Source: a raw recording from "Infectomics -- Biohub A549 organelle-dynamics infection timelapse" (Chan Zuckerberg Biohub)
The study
The archive images live human lung adenocarcinoma A549 cells carrying a fluorescent organelle reporter on Mantis, a combined label-free and light-sheet microscope, uninfected or infected with Zika or dengue virus. With this marker, 12 uninfected and 12 dengue fields are listed.

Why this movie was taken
It is one field of a systematic collection, not chosen for an event, and may be uneventful. Dengue virus was added at MOI 5. Top panel: fluorescence, green = TOMM20 (mitochondria). A viral sensor (magenta) is listed, but this well shows only background there, so its cells appear to lack it; no channel reports which cells are infected. Bottom panel: label-free phase of the same field, one plane. 33 frames, 24.9 min apart, from 5 to 18.3 h after infection (taking the archive's 'hours post perturbation' as the first frame); 0.168 µm per pixel. The fluorescence is a projection that may not span the whole cell depth, shown with gamma 0.7 and fixed contrast; the brightest parts can saturate. Bleaching, drift and focus are uncorrected. Fields of one well may overlap.

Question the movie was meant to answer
Do the mitochondria and the cells' appearance in phase change over these hours after dengue virus was added, and if so how?

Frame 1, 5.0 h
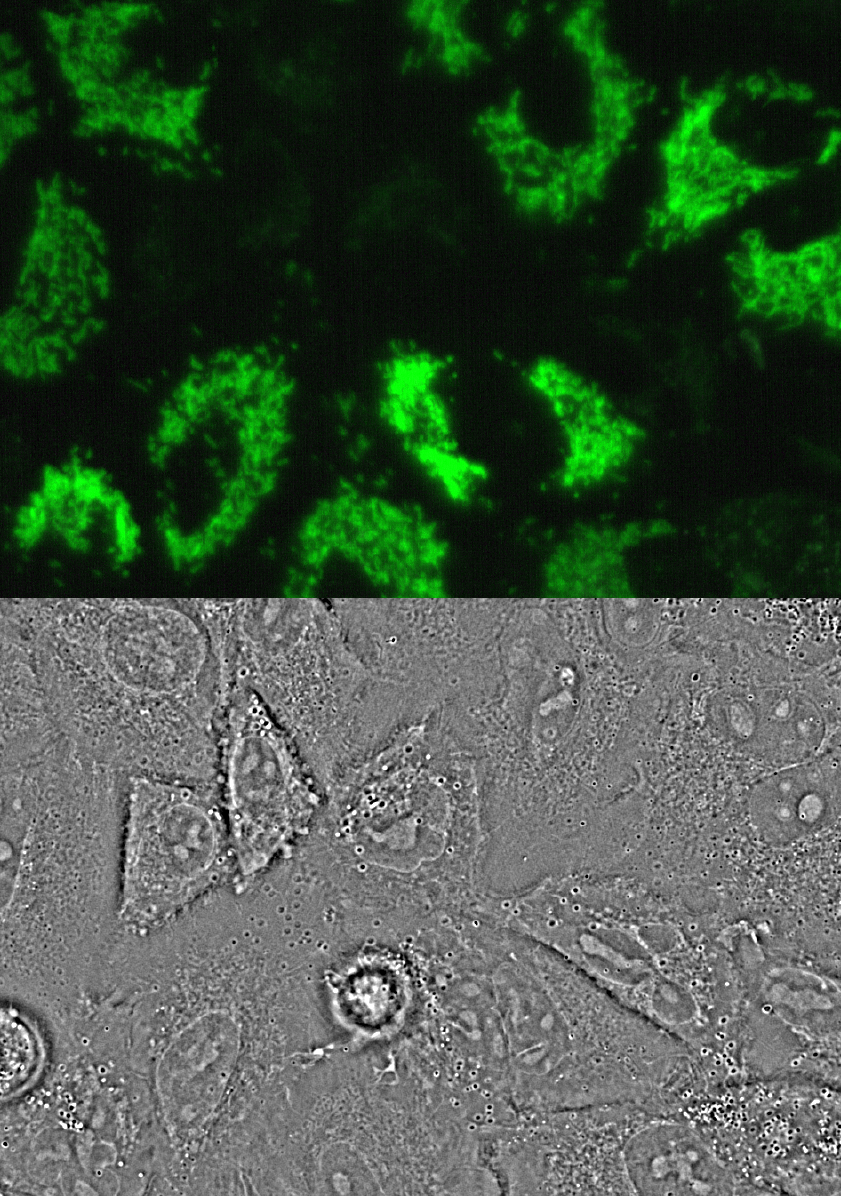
These are A549 cells, a lung adenocarcinoma line growing as a flat adherent layer, with a reporter on TOMM20, a receptor subunit of the outer-membrane complex that imports proteins into mitochondria. Mitochondria normally keep fusing, dividing and moving along microtubules, so their network reflects metabolism and stress. Dengue virus enters by endocytosis and replicates on ER membranes, which contact mitochondria. In other work, its NS4B protein elongated mitochondria by limiting DRP1-driven fission, whereas its protease cleaved mitofusins and favoured fragmentation, so either direction is plausible here. Mitochondria also carry MAVS, which relays RNA-virus sensing.

At 5 h most cells look healthy: they are spread, with smooth nuclear outlines, distinct nucleoli and refractile granules, probably lipid droplets or vesicles. Mitochondria crowd around nuclei as crescents or rings, mixing short rods with interlinked tubules and a few isolated pieces at the periphery. Two dense crescents flank a pair of adjacent nuclei, perhaps recent daughters or one binucleate cell. Several angular cells are almost dark, most likely because they express little reporter, so mitochondria can be followed only in some cells. Two rounded cells may be dividing or dying. Nothing yet identifies infection, and this mixed state is the baseline.

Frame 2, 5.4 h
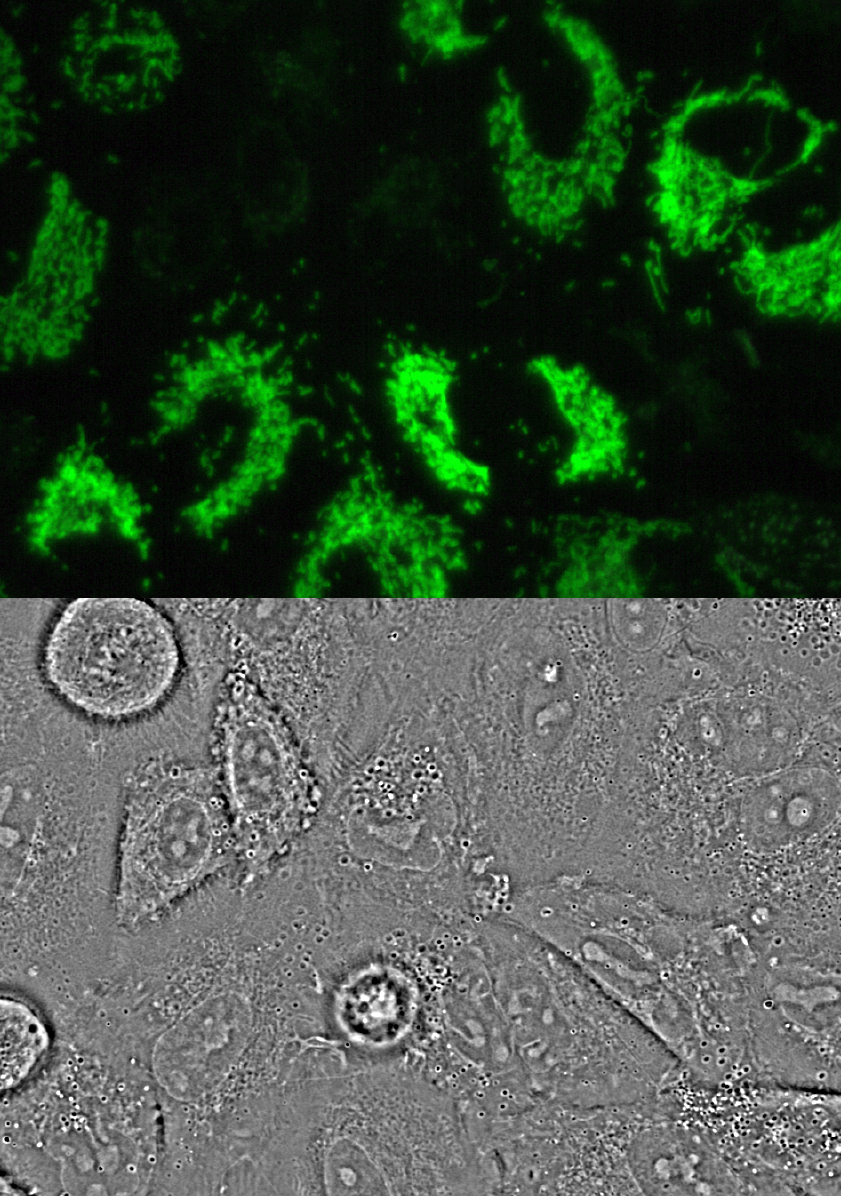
A flat cell beside the angular pair has rounded up, almost certainly to enter mitosis. Its nucleus was already mottled, without clear nucleoli, at 5.0 h, which suits condensing chromatin. Now the nuclear outline is gone, the cell is a large sphere fringed by fine radial fibres, probably retraction fibres, and its mitochondrial crescent has become short pieces around a central region holding few mitochondria, likely the spindle and chromosomes. In other cells, CDK1 drives rounding and activates DRP1, so this fragmentation probably reflects the cell cycle rather than dengue. The taller cell may also be incompletely sampled.

The small rounded cell has stayed compact and coarsely vacuolated, making death likelier than division, though its cause is unknown. Elsewhere, mitochondria remain perinuclear mixtures of rods and tubules; in one cell they trace a fuller ring around the nuclear region. Sharper focus makes individual tubules easier to see, so this is not evidence of elongation.

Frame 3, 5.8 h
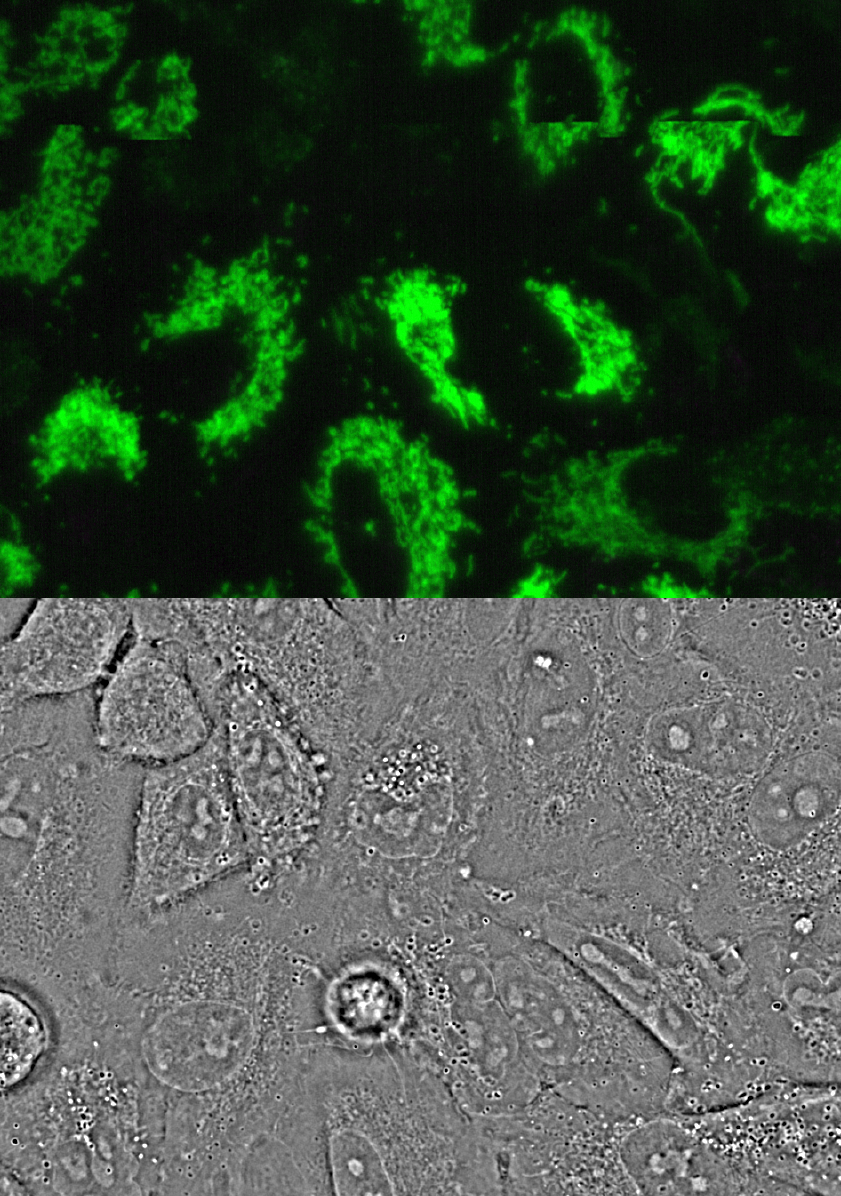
The rounded cell has completed division: where the single sphere stood, two daughters now sit side by side with a sharp boundary between them, confirming that its rounding and mitochondrial fragmentation belonged to mitosis. Both daughters inherited TOMM20-labelled mitochondria, seen as short pieces and small loops around a sparse centre where the nucleus is probably re-forming. They are already flattening, though neither nucleus is distinct yet. Division within about 25 min shows that this cell, whether infected or not, was not arrested in the cycle.

Among interphase cells, one in the upper right now has a long mitochondrial strand reaching from its network, where short separate rods lay before; transport along a microtubule or end-to-end fusion could explain this. Elsewhere, the perinuclear crescents persist. Much of the fluorescence has slipped relative to phase and has a seam, so the cut-off rings and shifted networks are not biological. The small rounded cell remains compact and vacuolated, still probably dying.

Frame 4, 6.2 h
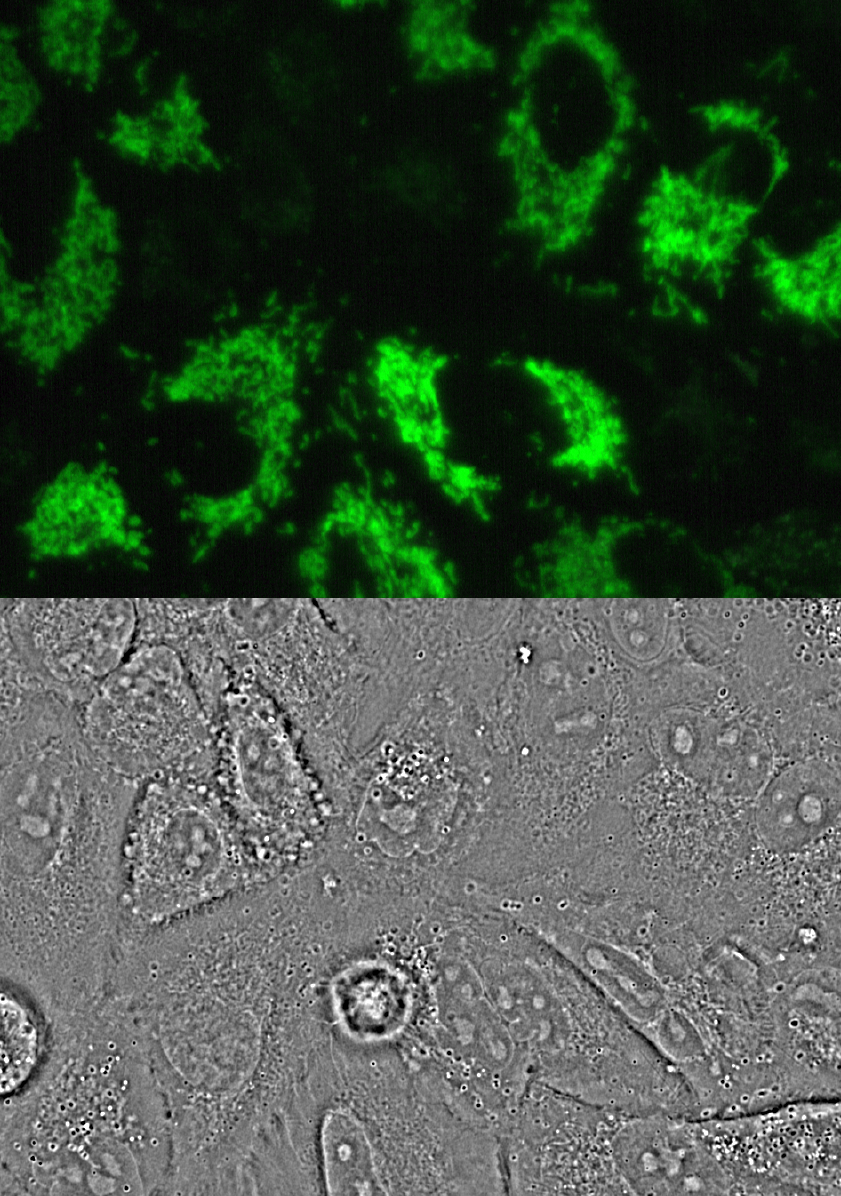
Both daughters are completing mitotic exit. Each now has a visible nuclear outline with nucleolus-like bodies emerging inside, and the cells are flatter, with a softer boundary between them. This suits nuclear envelope reassembly, resumed ribosomal RNA transcription and renewed adhesion. The lower daughter's mitochondria have gone from a ring of short pieces to an angular cluster with projecting ends, probably spreading along rebuilt microtubules; refusion is likely but not resolved.

In the angular, nearly reporter-dark pair, surface beading, already present on one cell at 5.8 h, now lines the other's edge too. Small blebs from cortical contraction or stress would explain it. Both nuclei keep their nucleoli, so this is not yet death, and its link to dengue is unknown.

The long mitochondrial strand has not lasted: short hooks and loops lie near its network, so it retracted, bent or divided. The other perinuclear crescents and rings persist, showing local remodelling rather than a field-wide shift.

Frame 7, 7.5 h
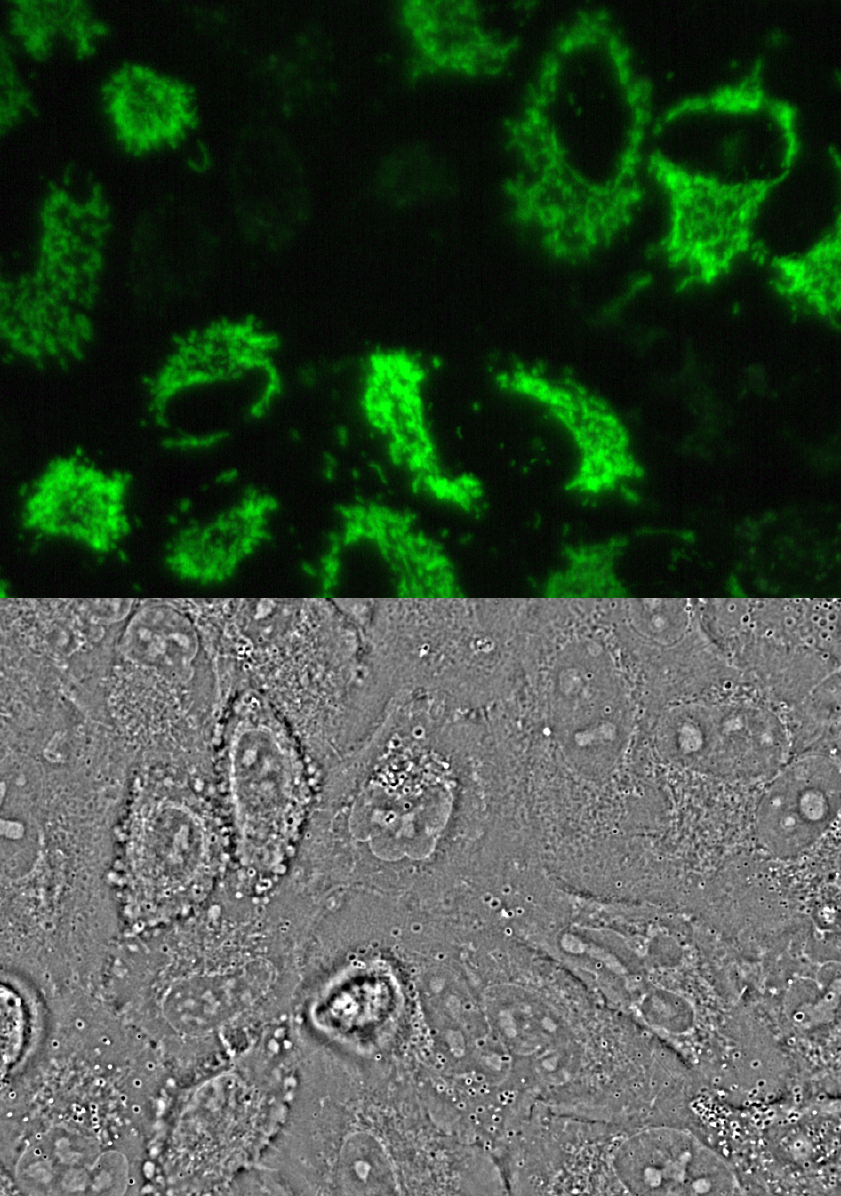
A second cell has now gone through mitosis. Its mottled nucleus at 6.2 h was probably prophase. By 6.7 h it was a sphere anchored by retraction fibres, with a diagonal metaphase plate and TOMM20-labelled mitochondria as short pieces kept out of the spindle region. By 7.1 h it had become two daughters with longer, aligned tubules, consistent with refusion and spreading along rebuilt microtubules. Now the upper daughter has a nucleus with nucleoli, and its mitochondria form a cap with thin arms around it. Some cells therefore still cycle normally, though their infection status is unknown.

The lower daughter has beaded edges like those of the angular pair. This weakens the earlier stress reading: the pair may also be respreading after division.

The small rounded cell has become angular and still refractile, so it may remain contractile, although a corpse could be deformed passively. In the upper right, an open mitochondrial arc has closed around a nucleus. Other networks keep their mixed form, with no shared shift attributable to dengue.

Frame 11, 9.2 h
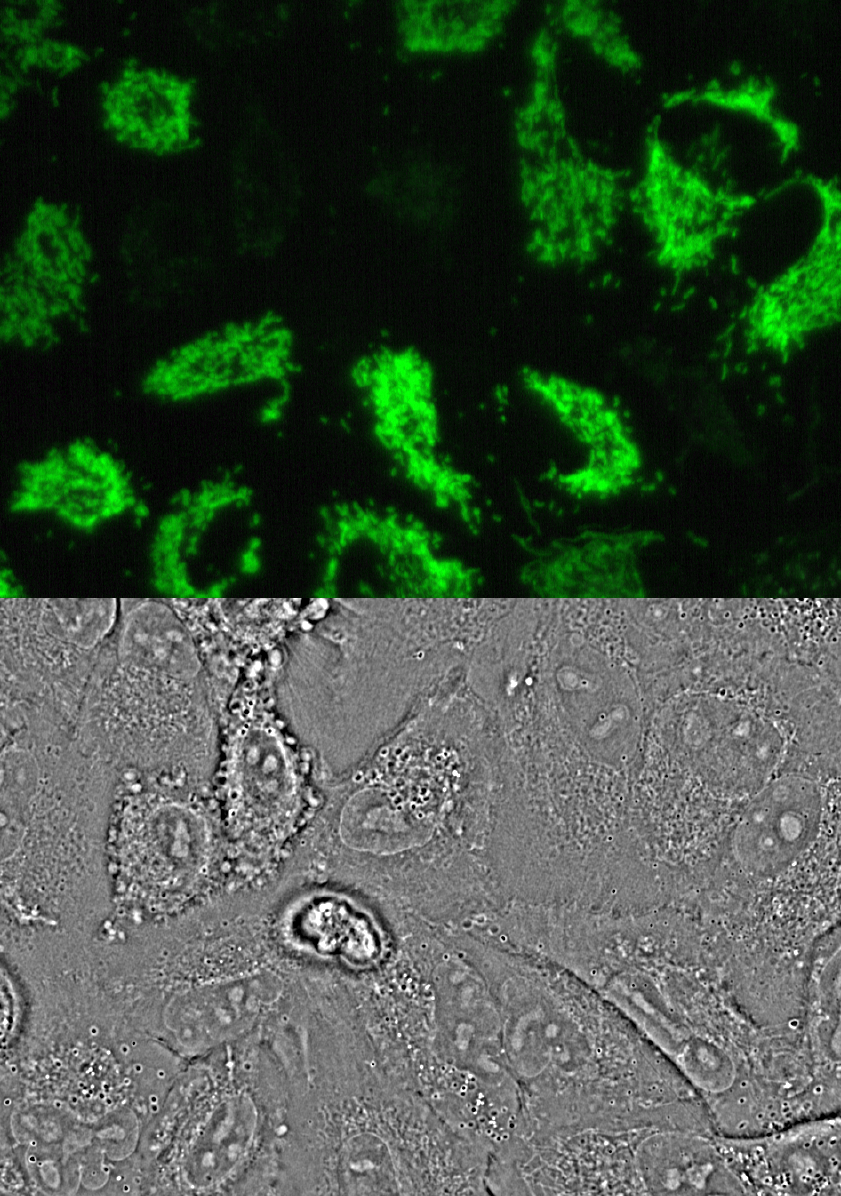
The younger daughters are returning to interphase. The lower one has flattened and lost most of its edge beading, and its mitochondria have opened from a compact cluster into a ring, then a C, around a nucleus with nucleoli. Its sister's mitochondria have drawn their thin arms into a one-sided perinuclear band. Beading there was thus transient, probably surplus membrane taken up during spreading, whereas the angular pair is still beaded more than three hours on. Slow respreading remains possible for the pair, because an uninfected cell of this line stayed beaded for over four hours after rounding up.

Beside that pair, a cell at the upper margin abruptly became refractile and coarsely blebbed by 9.2 h. Mitotic rounding or early death could explain this; there is no sign that dengue caused it.

The small vacuolated cell keeps changing shape, ending two-lobed, so contractility remains possible. The other cell that was round at 5.0 h, cut by the left margin, still has a rounded rim after four hours, too long for an ordinary mitosis.

In the upper right, two mitochondrial rings have opened and short rods lie beyond the networks, but a dim cell below bears long tubules. That suggests local remodelling, perhaps exaggerated by sampled depth, not field-wide fragmentation.

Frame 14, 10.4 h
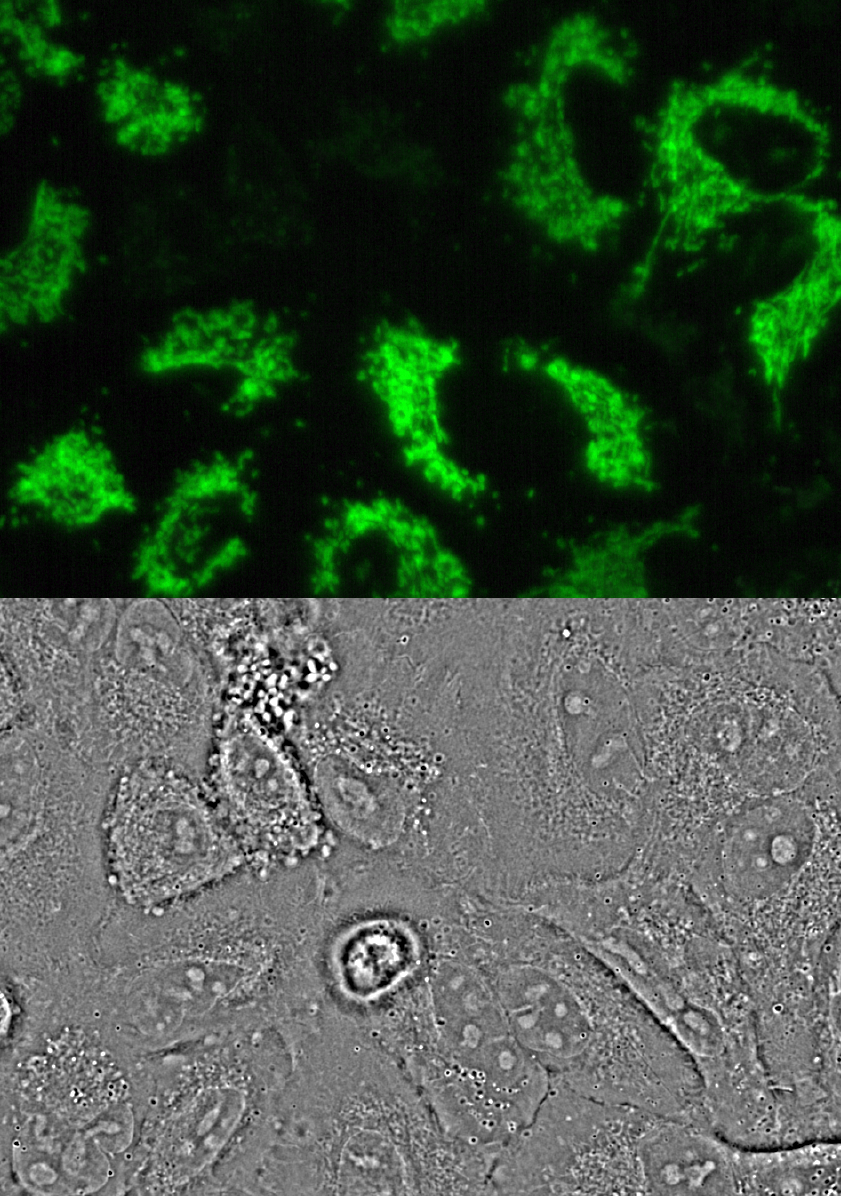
The cell at the upper margin now looks more like it is dying than dividing. By 9.6 h it had contracted into a compact cluster of coarse blebs, and by 10.4 h these have spread into a looser cluster, with no metaphase plate or paired daughters seen. In apoptosis, caspase-activated ROCK drives such actomyosin blebbing and fragmentation; respreading remains possible, and neither a viral nor a non-viral cause can be shown. The angular neighbours stay beaded but keep nuclei and nucleoli, so they have not followed it. The small vacuolated cell has rounded again and shifted, without settling its fate.

Surviving cells keep rearranging their mitochondria. In the upper right, one network has re-formed a ring around its nucleus and now sends out a long thin strand, probably pulled along microtubules, while the hooked crescent beside the paired nuclei has lost its lower limb. Some mitochondria look like small loops, but blurring at 9.6 h and limited resolution leave this uncertain. Elongated and short forms still coexist, so no dengue-wide shift is evident.

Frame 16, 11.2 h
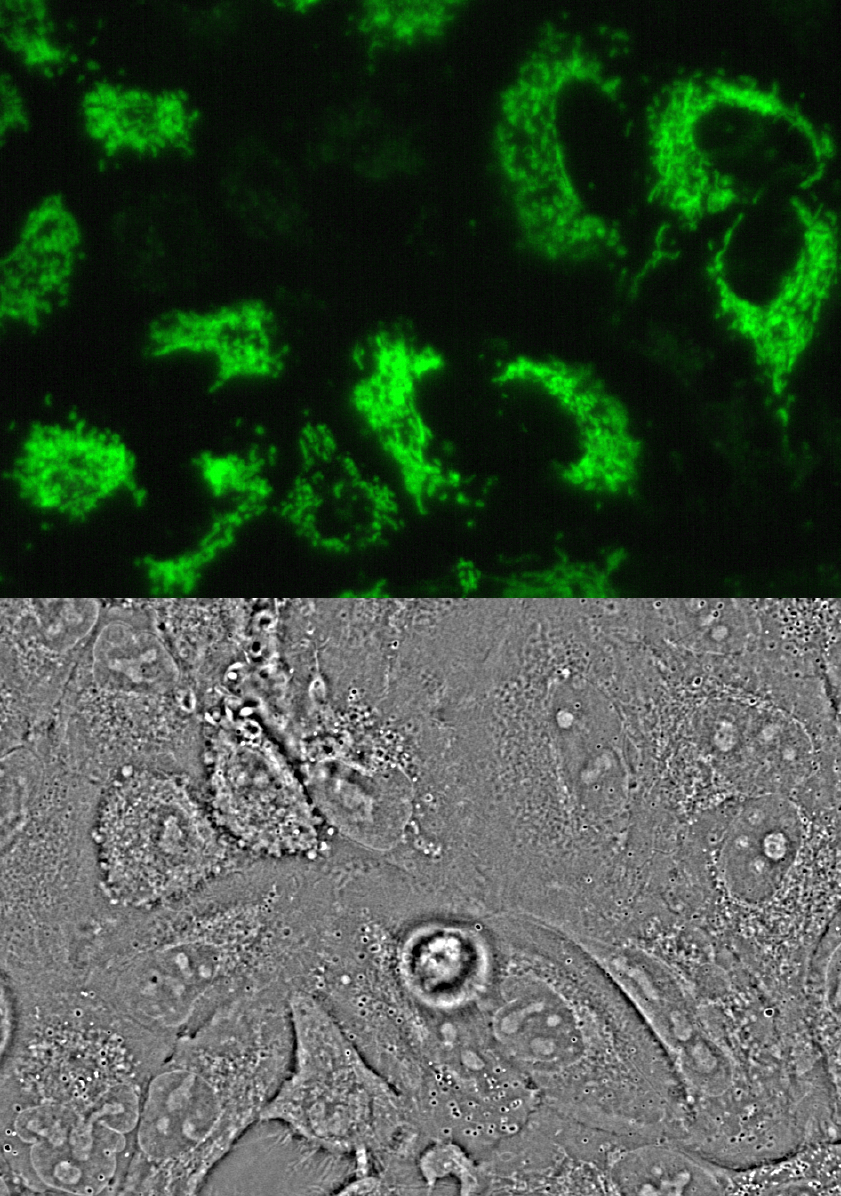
A flat cell at the lower margin is contracting hard, most likely through actomyosin tension or partial loss of adhesion. At 10.4 h it was still spread, with a nuclear outline and bright nucleolar material. By 10.8 h its edges had become steep and concave, opening gaps in the layer spanned by fine retraction fibres, and by 11.2 h it is a compact, pointed body whose nuclear outline is hard to see. Its TOMM20-labelled mitochondria have gone from a dense arch to separate short rods around a sparse centre, as in the earlier prometaphase cells, so entry into mitosis is not excluded. However, it has not become a smooth sphere and no metaphase plate is visible, unlike the dividing cells seen so far.

The blebbed cell at the upper margin now consists of fewer, hollow-looking vesicles and a thinned strand, favouring death over respreading.

In the upper right, the long strand has broken into wavy pieces, leaving a branched fragment apart from its network, probably by fission. The network below has become a cup around its nucleus. The vacuolated cell has crossed over its neighbours, by motility or passive drift. Mitochondrial changes still look cell-by-cell.

